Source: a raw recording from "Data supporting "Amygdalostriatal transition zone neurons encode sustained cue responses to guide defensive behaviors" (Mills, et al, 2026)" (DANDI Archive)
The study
The authors record from the amygdalostriatal transition zone (ASt), between the amygdala and the tail of the striatum, in freely moving mice, and ask how its Drd1a- or Drd2-expressing neurons represent reward and threat cues and how this relates to defensive behaviour.

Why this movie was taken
It is one of many recordings made to compare cell types, cues and trained versus unpaired mice. Male Drd2-Cre mouse J933 was trained on one tone paired with reward and another with shock; this is imaged trial 10 of 30, a reward-tone trial. A head-mounted one-photon Miniscope images a calcium indicator (not named) in Drd2-expressing ASt neurons; it brightens with activity. Left: fluorescence, mostly out-of-focus glow. Right: local change above each pixel's baseline (30th percentile of the clip), smoothed, diffuse background subtracted; active cells are bright spots, paired light and dark edges are residual motion. 140 frames, about 0.2 s apart (3 raw frames averaged each), 0 to 28.08 s. Tone starts at 8.9 s, nominally 10 s long. Reward or shock delivery is not logged; no port entry was detected. Tracked body speed is higher at about 12.6-16.8 s and after 21 s. Motion-corrected by the authors; contrast fixed; scale not recorded; the view may be rotated or mirrored.

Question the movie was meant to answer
Does activity of Drd2-expressing ASt neurons change around the reward-predicting tone, and if so in which cells, when and for how long?

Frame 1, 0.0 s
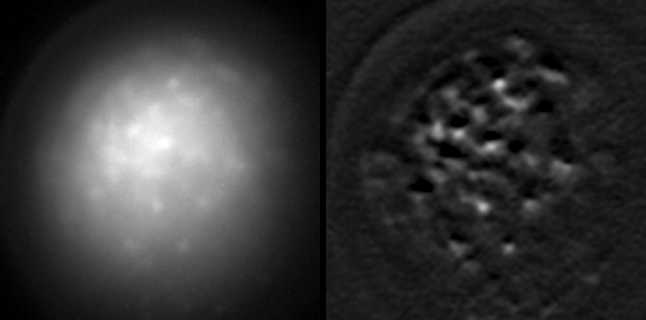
The Drd2-expressing neurons of the ASt are mostly, as elsewhere in striatum, probably inhibitory spiny projection neurons. Such cells rest hyperpolarised and fire sparsely, when enough excitatory input arrives together; in neighbouring tail striatum that input includes auditory cortex and thalamus. Dopamine acting on their Gi-coupled D2 receptors generally lowers excitability and shapes how cue inputs strengthen or weaken with learning. Spikes open voltage-gated calcium channels, and the indicator brightens as calcium enters the soma, then fades over a longer time than the spikes themselves. This mouse has learned one tone for reward and another for shock, so the trial asks whether the reward tone recruits, suppresses or bypasses these cells.

The tone is still 8.9 s away, so the population is in its pre-cue state. Indicator-filled tissue glows broadly, with a few somata faintly resolved, and the baseline-subtracted view shows many bright spots across the field. I would not read these as a synchronous burst: many have a dark patch directly beside them, mostly on the same side, as expected if the tissue is slightly displaced from its usual position. A few more isolated spots, toward the edge of the cluster, could be spontaneously active cells, but only independent rise and decay would show that.

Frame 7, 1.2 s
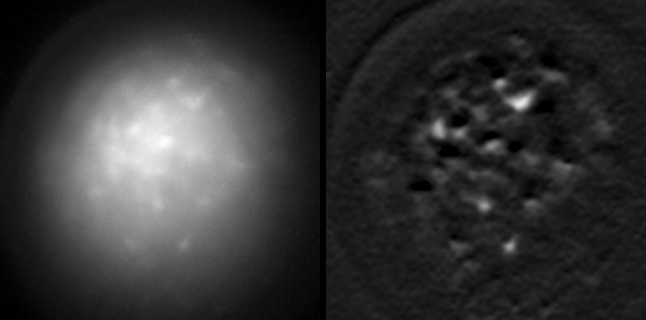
Drd2-expressing neurons become active on their own well before the tone, most strongly one in the upper part of the cluster. Its signal climbs steadily from about 0.4 s to 1.2 s and also emerges as a distinct patch in the raw fluorescence, while most surrounding spots hold or fade. Displacement should change neighbours together, so this independent rise is best read as calcium entering that cell, although its crescent outline may include a motion edge or a second, adjoining cell. A climb lasting most of a second suggests several spikes adding calcium faster than it is cleared, probably during a brief depolarised period driven by converging excitatory inputs.

An isolated cell at the lower edge also brightens to about 0.8 s and then begins to dim. The raw fluorescence shows the same rise once the tissue shift is allowed for, so this is probably a shorter bout of spiking rather than a motion edge.

Many paired light and dark patches weaken together, supporting the earlier view that they mainly reflect displaced tissue. Sparse spontaneous activity therefore sets the baseline against which any tone response must be judged.

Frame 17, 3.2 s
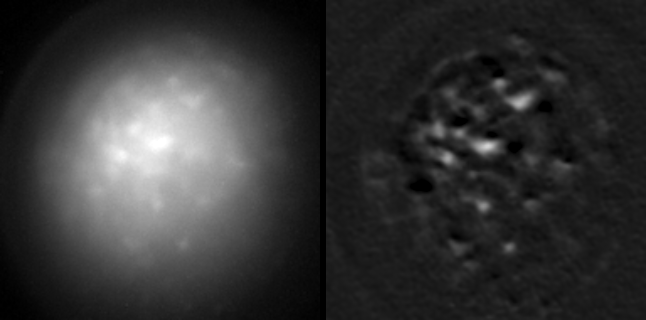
Two more Drd2-expressing neurons become active one after the other, still well before the tone, while the upper cell recovers. The upper cell's signal holds near its peak until about 1.8 s and then sags slowly, as expected when spiking drops and calcium is pumped out and unbinds from the indicator; the isolated lower cell also fades, so its earlier rise was probably a small calcium event.

A cell on the left of the cluster climbs from about 1.6 s to 2.6–2.8 s, then levels off. A central cell jumps between 2.8 and 3.2 s, suggesting a tighter burst of spikes. Both also brighten in the raw fluorescence while their neighbours stay steady, which argues against displacement, although some of the left cell's early rise could be a motion edge settling.

The staggered onsets suggest that each neuron reaches threshold on its own mix of inputs, rather than through one shared drive.

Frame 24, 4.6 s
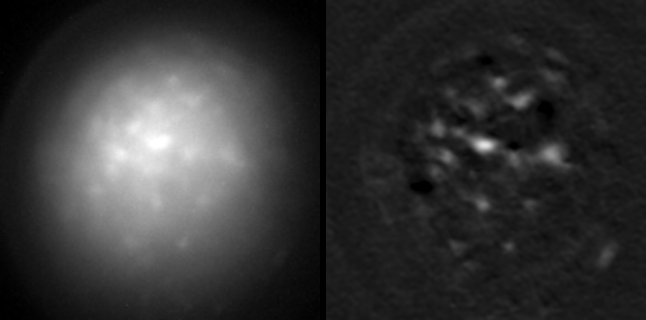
Activity keeps passing to new Drd2-expressing neurons, still more than 4 s before the tone. The central cell brightens further until about 3.6 s, holds to about 4.2 s and only then begins to dim. That revises the earlier idea of one tight burst: it probably went on spiking for around a second, with calcium entry roughly matching clearance at the plateau.

As it levels off, a cell on the right of the cluster climbs from about 4.0 s and is still rising at 4.6 s. It also brightens faintly in the raw fluorescence, while the upper and left cells fade, so shared displacement is an unlikely cause. An isolated, elongated source far outside the cluster, at the lower right, appears by 3.6 s and then persists; it is probably another active cell, perhaps stretched by the lens edge, or a process.

This sequence still fits independent spontaneous recruitment, though an unrecorded action or sensation could contribute.

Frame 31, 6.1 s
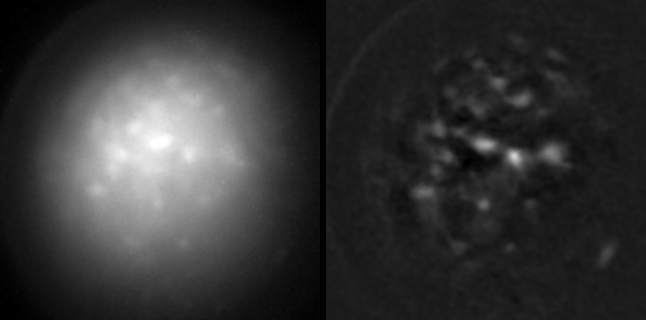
At least two more Drd2-expressing neurons become clearly active, still nearly 3 s before the tone. One, between the central and right cells, is already filling in a dark patch at 4.6 s and climbs without a break to 5.9 s, then holds, suggesting well over a second of repeated spiking. The central cell dims meanwhile, and the right cell levels off near 5.1–5.3 s and then sags, as expected when calcium clearance overtakes entry.

A cell at the lower left edge goes from a dark patch at 5.3 s to clearly bright by 6.1 s, and emerges in the raw fluorescence too. A dark patch at the upper right also fills in, with a faint raw spot there. This revises the earlier reading: some isolated dark patches were probably not motion edges but neurons quieter than their own clip baseline, which is set partly by later activity.

These overlapping onsets could reflect some shared input. The tissue also settles slightly, as other edges soften, but each of these rises remains when that shift is allowed for.

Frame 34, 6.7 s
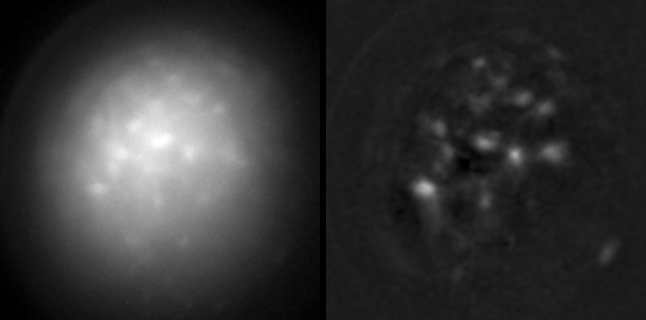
Two of the Drd2-expressing neurons recruited just before this keep accumulating calcium, while earlier participants decline, still about 2 s before the tone. The lower left cell brightens at every step from 6.1 to 6.7 s, in the raw fluorescence too, so it is probably still spiking faster than calcium is cleared. The upper right cell, barely above its surroundings at 6.1 s, becomes a distinct spot by 6.5 s and is brighter still at 6.7 s.

The central cell and the one to its right dim slowly, consistent with reduced firing and calcium clearance. Opposite changes in separate cells argue against a shared change in brightness. The lens-edge outline and several small paired edges fade as the two cells rise, so the tissue shift suspected earlier seems to be settling and is unlikely to explain them. The faint streak below the lower left cell could be a process or out-of-focus light.

Active cells therefore still turn over without the cue.

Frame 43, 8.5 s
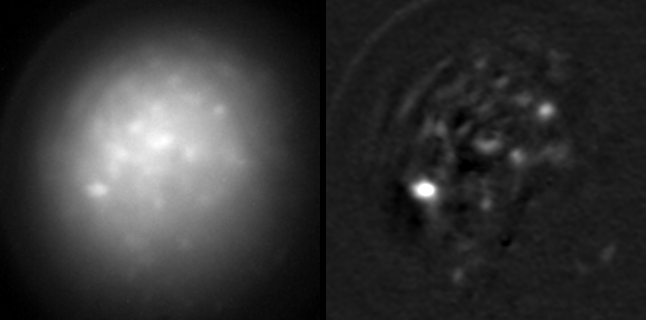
Calcium is now concentrated in two Drd2-expressing neurons while the earlier participants quieten, and the tone is still 0.4 s away. The lower left cell has been rising since about 5.5 s. Its display saturates by 7.9 s, but the raw fluorescence, which is not clipped there, is still edging upward at 8.5 s, so it probably keeps spiking for about 3 s, a longer bout than the others. The upper right cell climbs until about 8.1–8.3 s and then roughly levels off, so calcium entry and clearance are probably near balance. The right cell and its neighbour toward the centre keep fading, as does the isolated lower right source.

The faint streak below the lower left cell strengthens along with the soma, so it could be one of that cell's processes or light scattered from it. At 8.5 s the lens-edge arc and fine stripes return, so the tissue has shifted again and the weak new patches are not firm evidence of activity.

Both bright cells will enter the tone already elevated, so a later fall in them need not mean cue-driven suppression.

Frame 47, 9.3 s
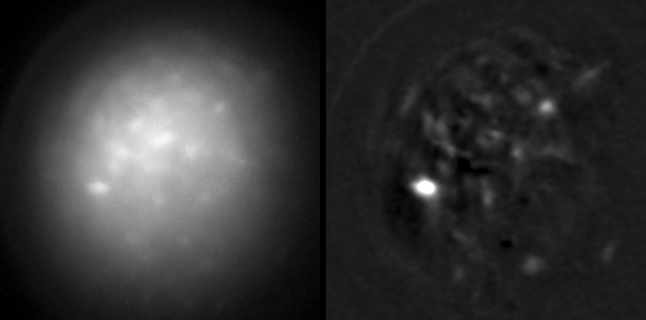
The tone has begun, and in its first 0.4 s it produces no broad calcium response among the Drd2-expressing neurons, but two separate sources start up almost together. An isolated cell beyond the lower edge of the cluster, flat at 8.9 s in the raw fluorescence, is up by 9.1 s and clearer at 9.3 s. An elongated source beyond the upper right cell begins to rise at the same time and strengthens in the raw fluorescence too; it is probably a cell stretched by the lens edge, or a process. Little displacement accompanies these rises. Their timing, within about 0.2 s of the tone, would suit excitation by auditory input, but pairs of cells also started within such a short window before the tone, so neither onset can be assigned to it.

The lower left cell is clipped in the change view, but its raw fluorescence stops climbing at about 9 s, after more than 3 s of rise. Its spiking has therefore probably slackened close to tone onset, by coincidence or otherwise. The upper right cell is nearly level. Slower recruitment remains possible, since somatic calcium lags spiking.

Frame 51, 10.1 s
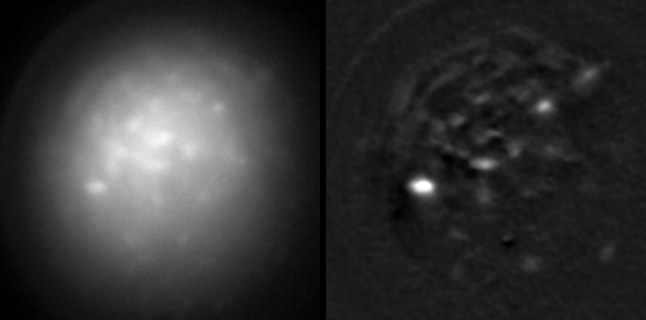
About 1 s into the tone, one further Drd2-expressing neuron becomes active, at the lower centre of the cluster, while the population still shows no broad response. Where a dark patch lay at 9.3 s, a band emerges by about 9.7 s and brightens through 10.1 s, with a matching patch in the raw fluorescence, so calcium is probably entering that soma during repeated spiking. Arcs return over the same interval, so displacement may shape its edges, though it would not explain the rise. Onset 0.6–0.8 s after the tone is compatible with a cue-driven input, but resembles the spontaneous recruitment seen earlier.

The two sources that started with the tone have already passed their peaks. The isolated lower cell tops out near 9.3–9.5 s and fades quickly, a brief event; the elongated source climbs to about 9.9 s and is only starting to fade.

The lower left cell still looks saturated, but its raw fluorescence has fallen steadily since just after tone onset, so calcium clearance now exceeds entry. The upper right cell stays nearly level, which argues against a shared brightness change. A fall from a spontaneous peak cannot by itself be called suppression by the tone.

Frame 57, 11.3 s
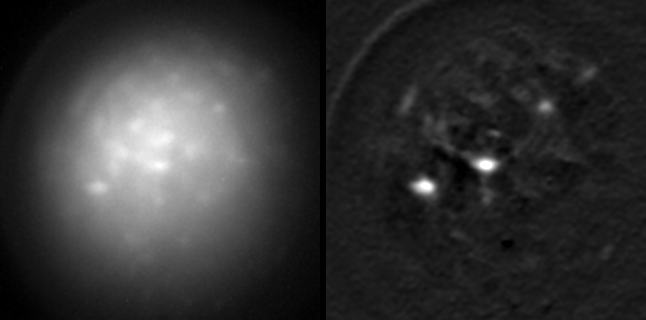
The lower-centre Drd2-expressing neuron turns out to be strongly active, with the largest new rise since tone onset. Its band brightens at each step from 10.1 s, becomes a compact soma by 10.5–10.7 s and reaches its peak at about 11.1 s, with a matching bright spot in the raw fluorescence. A rise lasting about 1.5 s suggests sustained spiking that keeps adding calcium faster than it is cleared. The lower left and upper right cells dim slowly over the same period, so a shared brightness change cannot account for it. The timing makes it a candidate tone-responsive cell, but one trial cannot separate this from the staggered recruitment before the cue.

Of the two sources that started with the tone, the isolated lower cell has almost faded, so its event was short, while the elongated one loses signal more slowly. The lens-edge arc sharpens and a streak emerges at the upper left edge while fine arcs fade, so a tissue shift probably explains these weaker changes, and perhaps the dark strip beside the active soma. About 2.4 s into the tone, there is still no population-wide response.

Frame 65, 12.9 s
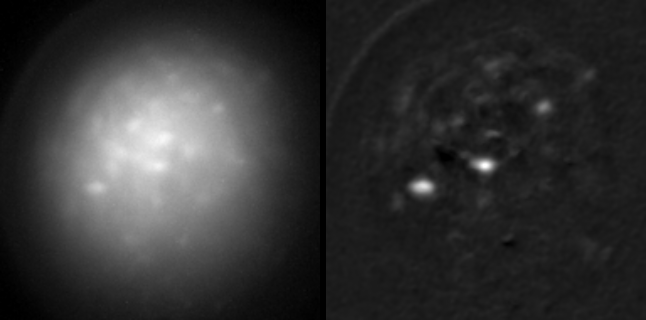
The lower-centre Drd2-expressing neuron now joins the lower left one in losing calcium, about 2–4 s into the tone, and no broad population response replaces them. Clipping makes both look steady until about 12 s, but in the raw fluorescence the lower-centre cell dims from about 11.3 s, straight after its peak, and the lower left cell simply continues the decline that began near tone onset. A small extra drop at 12.1–12.5 s appears in both, and in the upper right cell, so a slight shift or focus change probably contributes there.

Firing has probably slowed in each, so clearance outpaces calcium entry. Because the two began to fall about 2 s apart, as well as starting about 4 s apart, there is little reason to invoke a shared loss of drive or common inhibition. Both declines start before the faster movement at 12.6 s, so that movement did not trigger them.

The lower-centre cell's calcium entry thus lasted about 1.5 s, a bout rather than a response sustained through the tone. A soft patch at the top of the cluster brightens from about 12.3–12.5 s, also in the raw fluorescence, and may be a dim or out-of-focus cell, but tissue shift leaves it uncertain.

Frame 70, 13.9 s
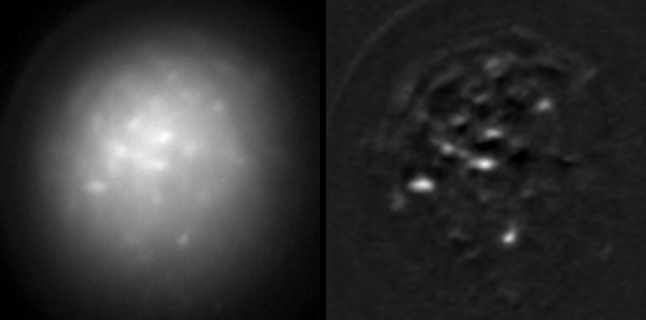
Two Drd2-expressing neurons that were active before the tone start up again about 4 s into it, while the two brightest cells continue to lose calcium slowly. The isolated lower-edge cell goes from a small dark patch at 12.9 s to a faint spot at 13.1 s and brightens through 13.9 s, in the raw fluorescence too, so it is probably spiking repeatedly. It occupies the same place as the cell active in the first second, not that of the brief event at tone onset. The spot on the left, from about 13.3 s, matches the left cell that rose at 1.6–2.8 s. Dark patches deepen and arcs sharpen around it, but its rise remains when the tissue shift is allowed for.

Both starts lie within about a second of the faster movement at 12.6 s, so movement-related input is as plausible as a delayed cue effect, and neither is new recruitment confined to the tone.

The central crescent also brightens, but a dark patch deepens beside it, so shift may explain much of that change. The soft patch at the top of the cluster brightens until about 13.7 s, which favours a real, dim cell. The upper right cell barely changes, so recruitment remains selective.

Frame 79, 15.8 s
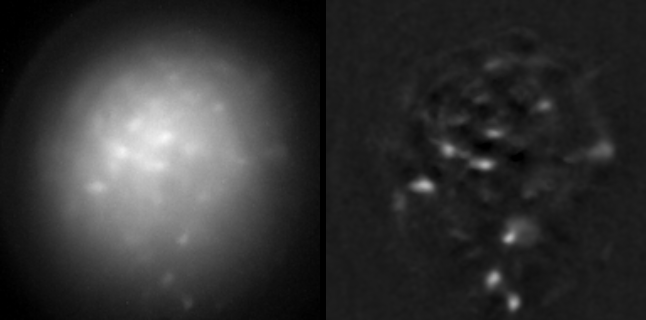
Several Drd2-expressing neurons are recruited in close succession about 5.5–7 s into the tone, the densest cluster of onsets since it began. Below the lower-edge cell, one neuron appears faintly at 14.5 s and climbs to 15.8 s; a second, farther out, is faint by 15.4 s and then brightens sharply. Both emerge in the raw fluorescence. Between 15.4 and 15.8 s, a broad, soft source appears beside the lower-edge cell and another at the right edge, probably active neurons out of focus.

Arcs and paired edges fade meanwhile, so displacement is an unlikely cause. The left spot stays bright as they settle, supporting a real active cell there. The lower left, lower-centre and lower-edge cells lose calcium slowly, so the active set is turning over rather than the whole population rising.

The near-coincident late onsets hint at shared excitatory input. They fall within the faster movement, so movement, approach or unlogged reward events could drive them as plausibly as a delayed response to the tone.

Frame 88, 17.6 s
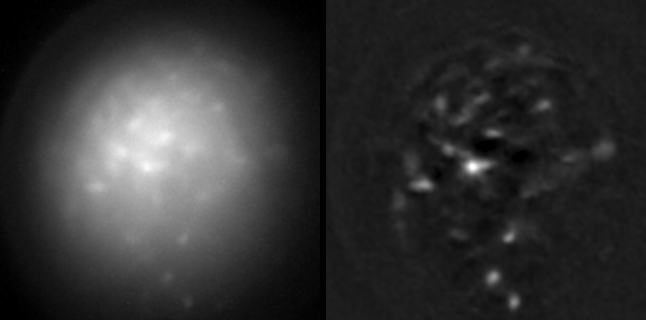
Recruitment carries on about 8 s into the tone, with at least three more Drd2-expressing neurons starting at 16.4–16.8 s while those recruited just before lose calcium. The strongest builds at one end of the lower-centre cell's band and becomes a compact, near-saturated spot by 17.4–17.6 s, matched in the raw fluorescence. Because the peak moves off the fading older soma, which shows no new rise, this is best read as an adjoining neuron spiking repeatedly. A small spot at the upper left climbs to about 17.4 s, and a softer source beside the lower left cell begins a slower climb. Both strengthen in the raw fluorescence while the tissue is nearly still, so displacement is an unlikely cause.

The two outer lower cells dim gradually, but the broad source beside the lower-edge cell largely disappears by 17.4 s. Its short life suggests a brief out-of-focus somatic or neuropil event rather than a sustained bout.

Individual bouts are thus short, but new cells keep replacing them. These starts fall in the last moments of the faster movement, so slowing, reward-related input or spontaneous drive remain as plausible as the tone.

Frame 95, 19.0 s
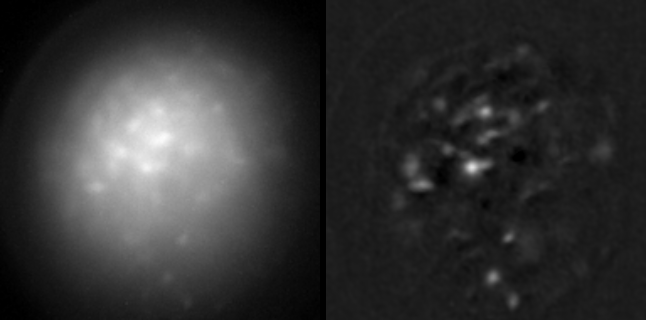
Drd2-expressing neurons continue to be recruited one or two at a time as the tone reaches its nominal end, with no population-wide response. In the upper part of the cluster, a compact soma emerges from diffuse signal at about 17.8–18.0 s, climbs to 18.6–18.8 s and then levels off. A matching spot appears in the raw fluorescence, so it probably spiked repeatedly for about a second. To its right, another cell begins a slower climb at about the same time and is still rising at 19.0 s. The softer source beside the lower left cell strengthens until about 18.6 s, probably a slightly out-of-focus neuron.

The strongly active neuron beside the lower-centre cell stays near saturation, then dims slightly from about 18.6 s, while the outer lower cells and the right-edge source keep fading as calcium is cleared.

The dark central patch fills in from about 18.8 s. Arcs return with it, but the raw fluorescence rises sharply there even when the shift is allowed for, so the central cell that was active at about 3–4 s has probably begun to spike again. The upper rises clearly precede tone offset; the central one starts so close to it that it cannot be placed before or after.

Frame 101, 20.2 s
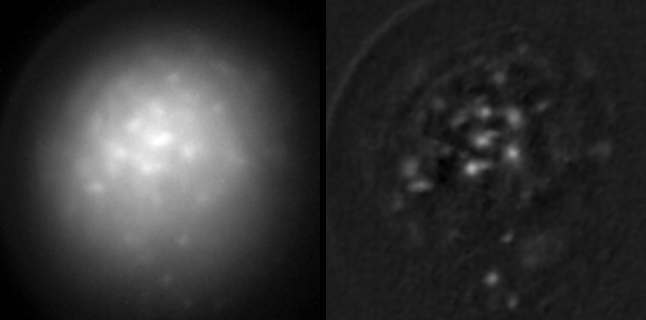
Around and just after the tone's nominal end, Drd2-expressing neurons that had been active earlier are recruited again alongside new ones. The central cell climbs until about 19.4–19.6 s and then holds or sags slightly. A cell to its right, a dark patch until about 19.2–19.4 s, climbs through 20.2 s in the raw fluorescence too. It sits where a cell rose at about 4.2–5.9 s, well before the tone, so these neurons can fire in repeated bouts without the cue.

The neighbour just above, already rising during the last second of the tone, steps up further from about 19.6 s. A small spot at the top of the cluster is visible by 20.2 s and has probably been rising since about 19.8 s.

Tissue shifts between 19.4 and 19.8 s, as the inner arcs fade and the lens edge sharpens, but all these rises remain when the shift is allowed for, so calcium entry explains them better. The strong lower-centre neuron and upper soma dim slowly as clearance outpaces entry. The new onsets precede the faster movement at 21 s. Tone offset, unlogged reward or spontaneous drive could each explain them.

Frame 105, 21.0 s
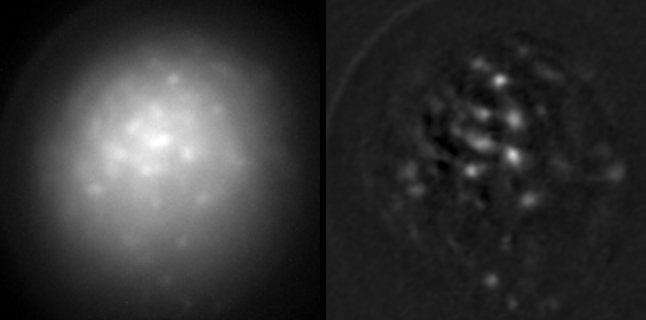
Recruitment of Drd2-expressing neurons continues 1.5–2 s after the tone's nominal end, now in well-separated cells. The top cell that had just emerged brightens steadily to 21.0 s. At the lower right of the cluster, a new soma is barely visible at 20.4 s, clear by 20.6 s and bright by 20.8 s, after which it levels off. Both stand out in the raw fluorescence, so calcium entry through repeated spiking is the likely cause. The right cell stays near its peak, while the strong lower-centre neuron dims as clearance outpaces entry.

A source with a thin streak also appears at the far right edge from 20.4–20.6 s, perhaps a soma and process, or a cell distorted near the lens edge.

These rises begin before the faster movement at 21 s, so that movement did not trigger them, although preparation to move could share their drive, as could tone offset or unlogged reward. At 21.0 s, dark stripes open on the left of the cluster as the tissue shifts, so dimming there is not firm evidence of suppression.

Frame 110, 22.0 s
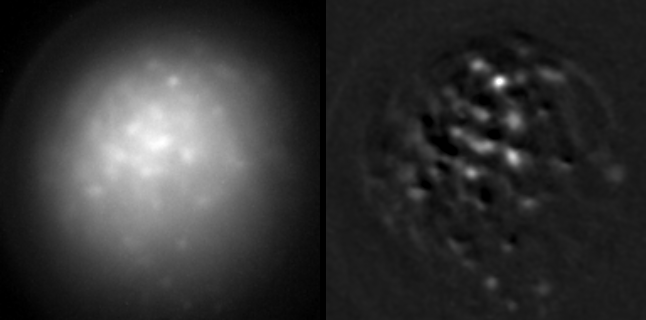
One Drd2-expressing neuron at the top of the cluster keeps accumulating calcium as faster movement begins, without any broad recruitment around it. Its spot nears display saturation by about 21.6–21.8 s, but the raw fluorescence is still rising at 22.0 s, so it has probably spiked repeatedly for more than 2 s since it emerged. Because the rise began before the movement, locomotion cannot have started it, though it could help sustain it.

The lower right soma dims steadily from its peak near 20.8–21.0 s, losing about half its rise within a second. That suggests a short burst, and shows that calcium can clear this quickly here, so the much slower fades of other cells probably include some continued firing. The right cell dims only slightly. The far-right source also weakens, and its streak disappears by 21.4 s while the source remains, so that streak was more likely a motion effect than an active process.

Dark patches deepen and inner arcs sharpen across the cluster, as expected if movement displaces the tissue. Apparent suppression there is therefore unreliable, and the faint spots appearing beside the top cell and beyond the lower edge are only candidates for activity.

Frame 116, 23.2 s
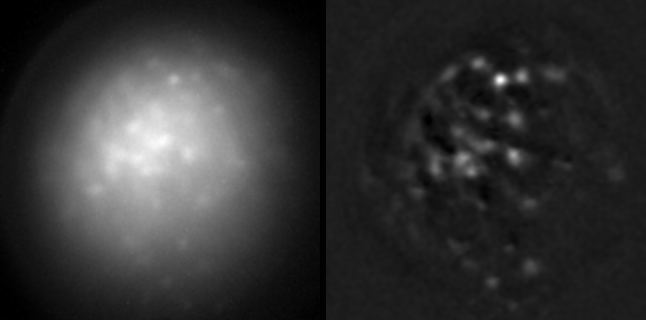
Several Drd2-expressing neurons are recruited within about a second of one another during the faster movement, 3–4 s after the tone's nominal end. The faint candidate beside the top cell brightens steadily to about 22.8–23.0 s and then holds, supporting real activity. On the left of the cluster, two cells start almost together at about 22.0–22.4 s and are still climbing at 23.2 s, the more central one faster; the raw fluorescence strengthens in both. Beyond the lower edge, a source is faint at 22.6 s, peaks at about 22.8–23.0 s and then begins to dim. It lies where the brief event occurred at tone onset, so that cell also fires short bursts with no tone playing, which weakens its case as a cue response.

The top cell peaks at about 22.6 s, after nearly 3 s of accumulation, and has begun to fall; the right cell dims too, so this is selective recruitment. Dark edges soften as an upper-left arc strengthens, but the left pair's rise remains when the shift is allowed for. These onsets follow the movement's start, making movement-related input plausible, but reward or spontaneous drive would also fit.

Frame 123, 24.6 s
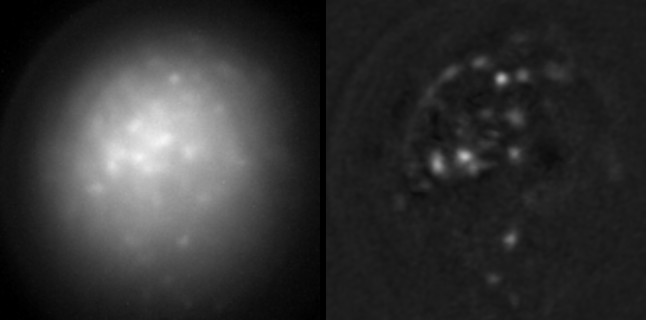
Two Drd2-expressing neurons on the left of the cluster keep accumulating calcium while the top and right cells decline, about 5 s after the tone's nominal end. The more central of the left pair climbs to about 23.8–24.2 s and then holds, whereas the outer one is still brightening near 24.6 s, so although they started close together, their bouts differ in length. The dark edges and streaks around them largely settle by 23.6 s, yet both cells strengthen, which supports real activity where displacement had been a concern.

Below the cluster, the lower-edge cell becomes active again, faint at 24.2 s and clearly bright by 24.6 s, its third bout in the clip after those at about 0.5 and 13–14 s. The briefly active source nearby fades out. The top and right cells each lose about a quarter to a third of their signal over the interval, as expected when clearance exceeds calcium entry.

Faster movement therefore accompanies continued turnover rather than a lasting population rise; this late recruitment could reflect movement, reward or spontaneous drive.

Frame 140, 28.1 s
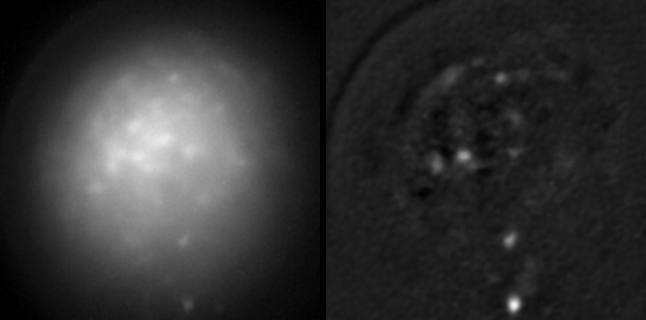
Activity in the main cluster of Drd2-expressing neurons subsides, while two cells below it become active in turn, 6–9 s after the tone's nominal end. The lower-edge cell brightens until about 25.5 s, then dims slowly as calcium clearance outpaces entry. The farthest one is barely visible at 26.9 s, bright by 27.5 s and brighter still at 28.1 s, with a spot in the raw fluorescence, so it is probably spiking repeatedly as the clip ends. It is the same cell that rose at about 15.4–16.2 s. Between them, a faint patch appears in the last frames where short bursts occurred at tone onset and near 23 s, and may be another one starting.

The top, right and outer left cells lose signal over several seconds, while the more central left cell declines less. The tissue stays nearly in place, so reduced firing is the main explanation, although strengthening lens-edge arcs suggest that focus may contribute.

On this one trial, the reward tone evokes no evident population response. Selective bouts occur before, during and after it, several of them in the same cells, so any cue-responsive cells could be identified only by consistent timing across trials.

